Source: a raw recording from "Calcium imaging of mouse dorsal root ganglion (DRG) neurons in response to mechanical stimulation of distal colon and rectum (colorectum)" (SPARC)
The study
The authors keep mouse colorectum, spinal nerves and ganglia (T12 to S1) connected ex vivo in 32-34°C Krebs solution, and image sensory neurons while stimulating the colorectum mechanically or chemically, to characterize their chemosensitivity and map where they lie.

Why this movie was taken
It is one recording of many, covering different ganglia, mice and stimuli; nobody selected it, so it may be uneventful. It shows the T12 ganglion of mouse 20200901 (saline group). The file name indicates graded distension (15 to 60 mmHg steps); onset times are not recorded. VGLUT2 sensory neurons express GCaMP6f (brighter when calcium rises); widefield. Only a small share of a ganglion's neurons serve the colon. Left: fluorescence, reduced in size. Right: same field, aligned, each spot's rise over its baseline relative to its surroundings (black none, white 5%), lightly smoothed; it hides field-wide changes, and focus shifts, movement or debris can light it up. Rings or crescents during shifts are probably dust. One frame in 7 of 1225 was kept (175 frames), so brief events can be missed. No time stamps (complete recordings in this series last about 30-35 s) or scale.

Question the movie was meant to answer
Do any neurons in this ganglion change their calcium signal during colorectal distension, and if so, where and when?

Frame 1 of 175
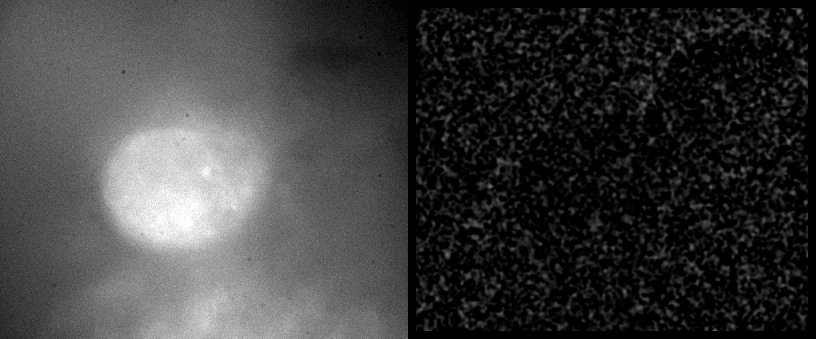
The T12 dorsal root ganglion, the glowing oval here, houses the cell bodies of sensory neurons, a small share of which probably send an axon to the colorectum and another into the spinal cord. When distension stretches the gut wall, mechanically gated channels in the colonic endings depolarise them, and spikes travel up the nerve and can invade the soma, where voltage-gated calcium channels open. GCaMP6f in the VGLUT2 neurons binds that calcium and brightens, so a soma's signal reports spikes reaching it, rising quickly and fading over a few hundred milliseconds or more after firing stops. The experiment asks which somata, if any, follow pressure steps from 15 to 60 mmHg; thoracolumbar afferents in other work include ones that answer only at higher, noxious pressures.

For now the ganglion appears to be at rest. Its glow is the pooled baseline of many overlapping, out-of-focus neurons, with one compact brighter spot toward one side that could be a soma with more indicator or higher resting calcium; brightness alone does not mean firing. The rise map holds only fine speckle across ganglion and surroundings alike, with no soma-sized rise, so no neuron is detectably responding yet. Whether the colon is already pressurised cannot be told.

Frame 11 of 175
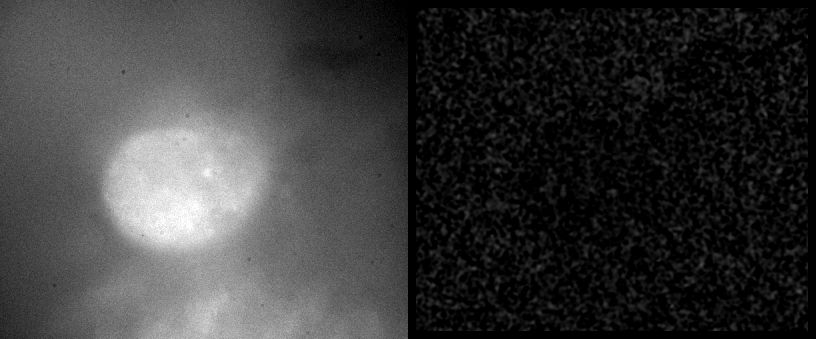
A neuron in the lower part of the ganglion probably ends a bout of firing as the recording opens. A compact, soma-sized rise of about 1% stands out there around frame 3, once the speckle of the first frames has settled, and fades to half by about frame 8, roughly a second if the recording has the usual length. That is slow for a single spike seen with GCaMP6f and would suit a burst that has just stopped. The signal is small and the recording is only beginning, so bleaching or a slight focus change remains possible. The rest of the ganglion is at rest, and the compact bright spot keeps its level.

Between about frames 8 and 11 the ganglion and the tissue beside it shift together by about a tenth of a soma's width. This may be the gut tugging on its nerves as the first pressure step arrives. No soma brightens with it, so no afferent is yet seen to be recruited. The broad, weak band beside the dark region lies outside the ganglion, is far larger than a soma and dwindles steadily, so it more likely reflects tissue or fluid settling than neuronal activity.

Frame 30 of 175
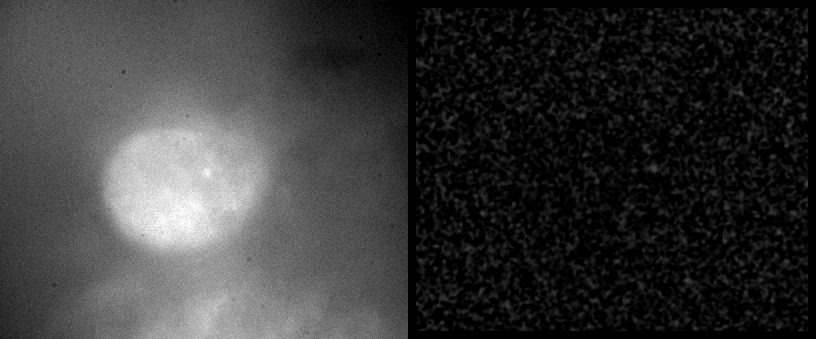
One neuron near the ganglion's edge, beyond the steadily bright spot, probably fires two short bursts while the rest of the ganglion stays quiet. A compact, soma-sized rise of about 2% builds from frame 20, peaks at 23, falls by 26, and returns more weakly at 28 to 30, about a second later if the recording has the usual length. A soma invaded by a few spikes, falling silent and firing again would produce this, and out-of-focus light from neighbours would dilute the fractional change. Speckle elsewhere in the ganglion does not reach this level, and the repeat comes at the same place, so chance noise is unlikely.

The tissue holds the displaced position it took near frame 9, so the gut is probably being distended through these bursts. The neuron nevertheless starts about two seconds into that displacement and pauses while it continues, with no other soma recruited. A distension-driven afferent would usually fire most as the pressure rises and continue more weakly while it is held, so a late, broken response and spontaneous firing are both possible.

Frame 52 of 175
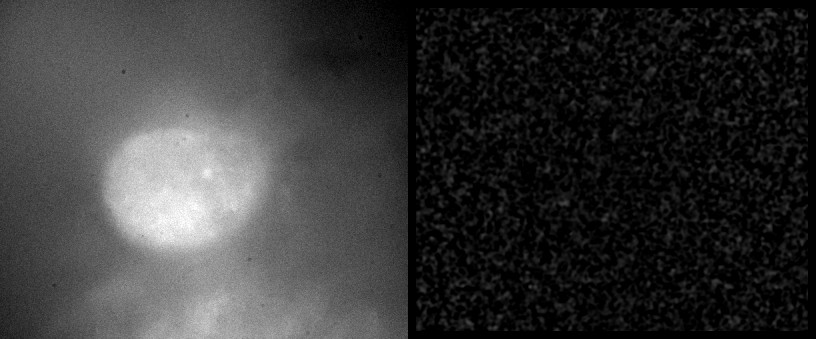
Two neurons in the lower ganglion begin to raise their calcium at the end of this stretch, after about three seconds of quiet. From about frame 48 a faint, soma-sized rise grows in the central-lower ganglion, and a smaller one appears at 49 to 52 nearer the lower edge. Both are weak, a little over 1%, but they climb over several frames and stay in place, which suggests repeated spikes more than a single one. The edge neuron has fallen back to baseline by frame 32 and stays silent.

The tissue slid back towards its starting place at about frame 32 and was displaced again at about frame 40, as if one pressure step ended and a second began. The edge neuron's silence through the second displacement counts against a simple pressure response. The two lower neurons start some one and a half to two seconds after it begins. In other recordings, lumbar splanchnic nerve discharge peaks early in a sudden distension and then declines to a sustained level (PMC6971316), so this delay fits a high-threshold or slowly recruited afferent only loosely. The steadily bright spot keeps its level.

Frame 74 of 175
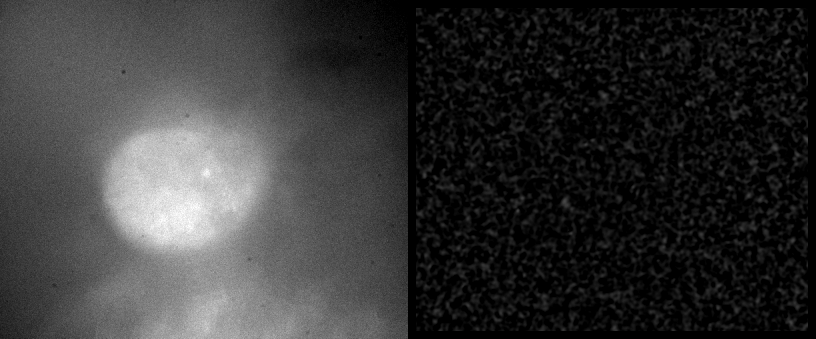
One sensory neuron in the central-lower ganglion now holds its calcium raised, the first sustained change in this recording. Its rise reaches a plateau of 1 to 2% by about frame 56 and stays there without a break through frame 74, about four seconds if the recording has the usual length. GCaMP6f would fade well within that time after a single burst, so repeated spikes are probably still reaching the soma.

A second, smaller spot nearer the lower edge peaks at frames 55 to 59 and sinks slowly into the speckle by about 66 to 70. It had started to rise with the first, and its episode lasts three to four seconds, so this cell seems to fire for a while and then stop, without the brief onset burst of a rapidly adapting neuron.

The tissue returns towards its starting position from about frame 65 to 72, probably a pause between pressure steps. The central-lower neuron keeps its level through that return, and a slowly adapting afferent would be expected to fall when the wall relaxes. Ongoing discharge that does not depend on pressure therefore fits it better, although an after-discharge is possible. The plateau does not follow the movement either, which argues against a focus artefact.

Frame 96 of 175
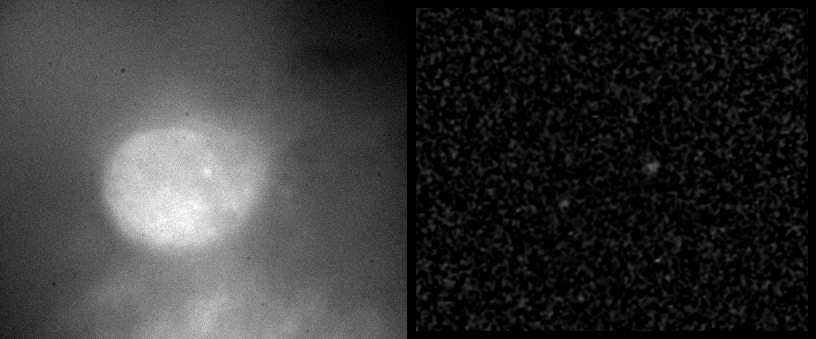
The neuron near the ganglion's edge, beyond the steadily bright spot, fires again in two bursts, stronger than before. Its calcium rises at frames 80 to 82, is back to baseline by 87 to 89, then rises more strongly, to 2 to 3%, with a peak at 94, and is still up at 96. Those bursts start about two seconds apart if the recording has the usual length. GCaMP6f cleared between them, so spikes probably paused and resumed. The place is the one that lit around frames 23 and 29.

The central-lower neuron keeps its raised plateau throughout, a little over 1% with only small fluctuations, consistent with continued firing. The two cells do not rise and fall together, which argues against a shared focus change.

The tissue is displaced once more from about frame 72 and held there, probably a third and higher pressure step. The edge neuron's bursts fall inside it, as its first pair fell inside the first displacement, but they begin well over a second after the onset, break off while the tissue is still displaced, and had no counterpart in the second. Pressure may favour its firing, yet intermittent spontaneous discharge fits at least as well.

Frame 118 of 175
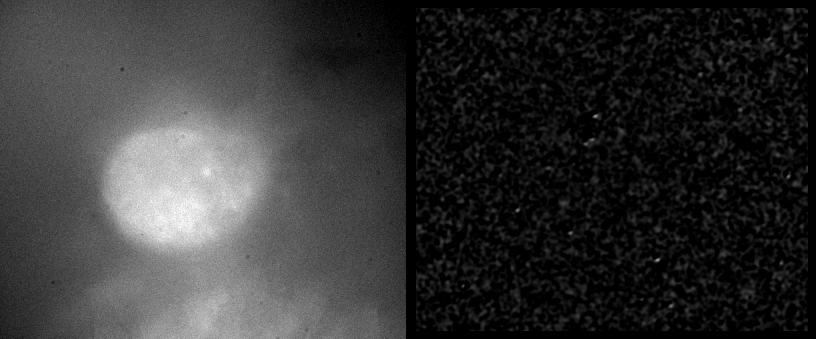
The edge neuron stops firing, or drops to a rate its soma does not report: its calcium falls from frame 95 and reaches baseline by about 102, a little over a second if the recording has the usual length. That is about what GCaMP6f needs to clear once spikes thin out and cease. The fall comes as the tissue returns towards its starting place near frame 97, so the end of a pressure step could have ended the firing, though the cell had paused earlier without any such return.

The central-lower neuron outlasts it. Its rise persists through frame 118 at roughly 1%, only slightly lower than before and dipping briefly at 103, which suggests firing that carries on across the pause.

From about frame 105 the tissue is jolted again and less steadily, probably by the fourth and strongest step, yet no further soma is recruited and the edge neuron gives no convincing answer. Higher-threshold afferents are therefore not evident in view. The sharp specks from frame 107 onward are smaller than somata, appear together inside and outside the ganglion and recur at fixed places, so they are probably dust exposed by this movement, not firing.

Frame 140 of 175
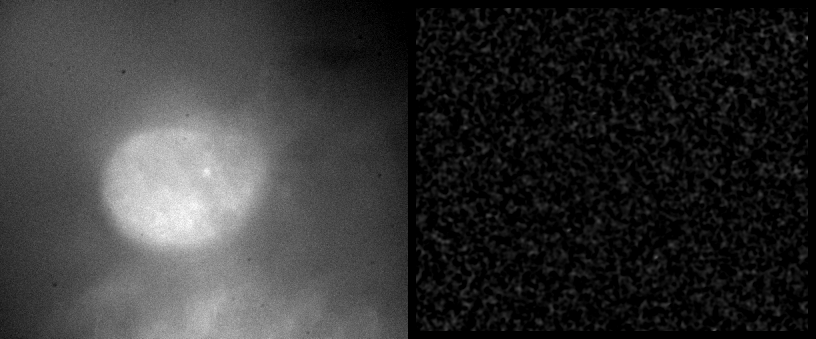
A different neuron in the lower ganglion, the one that faded in the opening frames, fires again while the central-lower neuron winds down. Its soma-sized rise of 1 to 2% begins at about frame 125, peaks at 132 to 133 and sinks into the speckle from about frame 140. If the recording has the usual length, that is about three seconds, longer than GCaMP6f needs to clear after a single spike, so a bout of repeated spikes fits better. It lies about one soma width from the smaller spot of frames 49 to 65 and well apart from the central-lower neuron.

The central-lower neuron's plateau, held since about frame 50, weakens from about frame 120 and is nearly lost by 140, a gradual decline that suggests falling spike rate more than an abrupt stop.

A fainter rise appears beside the steadily bright spot at frame 128 and lingers near the speckle level, so a weakly active soma there is possible.

The tissue comes to rest near frame 130, probably as the last pressure step ends. The lower neuron starts four seconds into that step and outlasts it, so its timing does not follow distension. The sharp specks mostly fade by 133, and the soma-sized rises outlast them, which favours calcium.

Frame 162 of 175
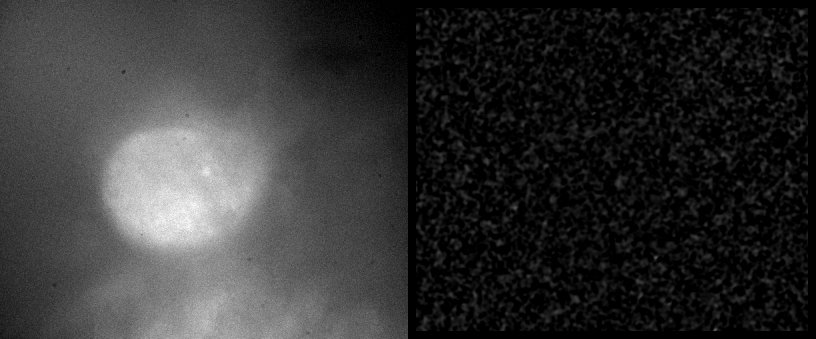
The edge neuron probably fires one more short burst, about 10 to 12 seconds after its last clear activity near frame 97 if the recording has the usual length. A compact, soma-sized rise of about 2% appears at its place, beyond the steadily bright spot, at frames 153 to 156. It is absent at 151 and gone by 158, so it lasts roughly a second, about what a few spikes would leave in GCaMP6f. The tissue has lain still since about frame 135, so this burst comes after the pressure steps have probably ended. With its earlier silent and active displacements, that makes intermittent spontaneous discharge more likely than a distension response.

A soma beside the bright spot holds a faint rise of about 1% through most of this stretch, clearest between frames 142 and 157. It is close to the speckle in any one frame but stays in place for several seconds, so a weakly active neuron is more likely than noise. It too begins as the displacements end. The central-lower neuron and the lower neuron are silent, and no wider recruitment marks another pressure step.

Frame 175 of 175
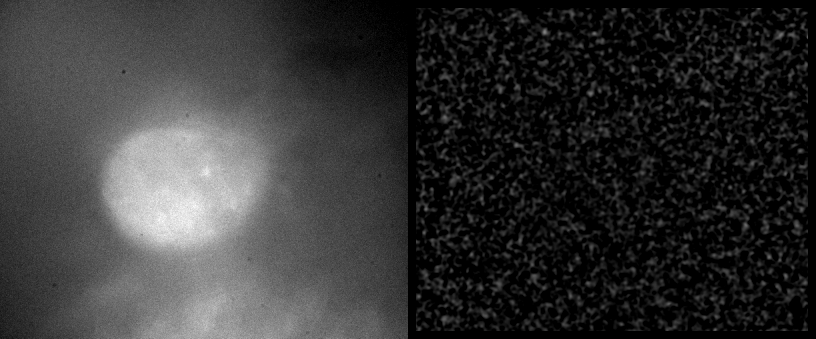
The ganglion's neurons end the recording quiet. The edge, central-lower and lower neurons show no further soma-sized calcium rise after frame 162, and the faint rise beside the steadily bright spot dies away between about 163 and 172, as weak firing that slows and stops would do. The stronger speckle at frame 175 covers ganglion and surroundings alike, so it is noise, probably from less smoothing at the recording's end, and not late firing.

Across the whole movie, about five somata are plausible firers: the edge neuron in short bursts (around frames 23, 29, 82, 94 and 154), the central-lower neuron in one long plateau (about 48 to 140), two neighbouring lower neurons in bouts of a few seconds (about 49 to 65, and 125 to 140 after a fading rise at the start), and faintly the one beside the bright spot (128 to about 165). The tissue was displaced four times, near frames 8 to 32, 40 to 64, 72 to 97 and 105 to 130, probably by the four pressure steps. No neuron rises with each displacement or grows from one to the next, so spontaneous discharge is more likely than a distension response. Without the pressure trace, colonic input to these cells is neither shown nor excluded.

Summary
The T12 ganglion holds sensory cell bodies, a few of which probably serve the colorectum. Stretch opens mechanically gated channels in colonic endings. Spikes that reach the soma open calcium channels, and GCaMP6f brightens. In this recording nearly all neurons stay at baseline, and about five soma-sized sites depart from it by only 1 to 3%.

The edge neuron fires in short bursts at frames 20 to 30 (about 4 to 6 s, assuming a 30 to 35 s recording), more strongly at 80 to 100 (about 14 to 20 s), and once more at 153 to 156 (about 26 to 31 s). The central-lower neuron holds one continuous plateau from about frame 48 and fades over 120 to 140 (about 8 to 28 s). Two neighbouring lower neurons each have a bout of a few seconds, one at frames 49 to 65 and the other at 125 to 140 after a fading rise in the first second or two. A soma beside the bright spot is faintly raised from 128 to about 165. The ganglion ends quiet.

The tissue itself shifts four times, near frames 8 to 32, 40 to 64, 72 to 97 and 105 to 130. These are probably the four pressure steps, because neurons in an L6 recording of the same series brighten on this same timetable and the lab's earlier protocol used four steps of 5 s (PMC6513768).

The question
Yes for calcium changes, probably no for distension as the cause. The edge neuron (clearest at frame 94) and the central-lower neuron (clearest at 56 to 60) are the most convincing. The two lower neurons are probable, and the one beside the bright spot is uncertain.

None follows the displacements. The edge neuron is active in the first and third, silent in the second, gives no convincing answer in the fourth, and fires again after the last. The central-lower neuron starts well into the second and does not fall in the pauses. The second lower neuron outlasts the fourth, and the soma beside the bright spot becomes active about when it ends. No site shows responses that repeat or grow with the steps. In a second distension recording of this ganglion, the edge and central-lower sites stay silent, and the lower site and the one beside the bright spot light at other times, although its focal plane may differ. Spontaneous or slowly varying firing is the likeliest reading. The step times are inferred from movement, and weak, deep or brief responses could be missed. Few responders would be no surprise: tracing in mice finds only scattered distal-colon neurons at T10 to T12, and more at T12 from the proximal colon (PMC11263295).

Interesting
1. The edge neuron fires in separate episodes, with gaps from about one to more than ten seconds. This could be spontaneous bursting, or firing that pressure favours but does not set. I am confident of the repeated activity and moderately sure it is not a simple distension response. Contractions are a less likely trigger if the bath contained nifedipine, as in the lab's earlier preparation (PMC6513768). Many identical steps with long undistended periods, and local anaesthetic on the nerve between gut and ganglion, would separate peripheral drive from firing that arises in the ganglion.

2. The central-lower neuron stays raised for about 15 seconds across steps and pauses alike. This could be steady low-rate firing whose spikes GCaMP6f merges, or a slow calcium rise without spikes. Confidence that the plateau is real is moderate to high, and that it is firing is moderate. Faster, sharper imaging with intracellular recording would tell, and retrograde labelling from proximal and distal colon would show whether it serves the gut.

3. The compact bright spot stays bright without a sustained rise. It could be a silent neuron with much indicator or high resting calcium, or not a neuron at all. Confidence is low. Optical sectioning would show whether it is a soma, and nerve stimulation or potassium would test whether it can respond.

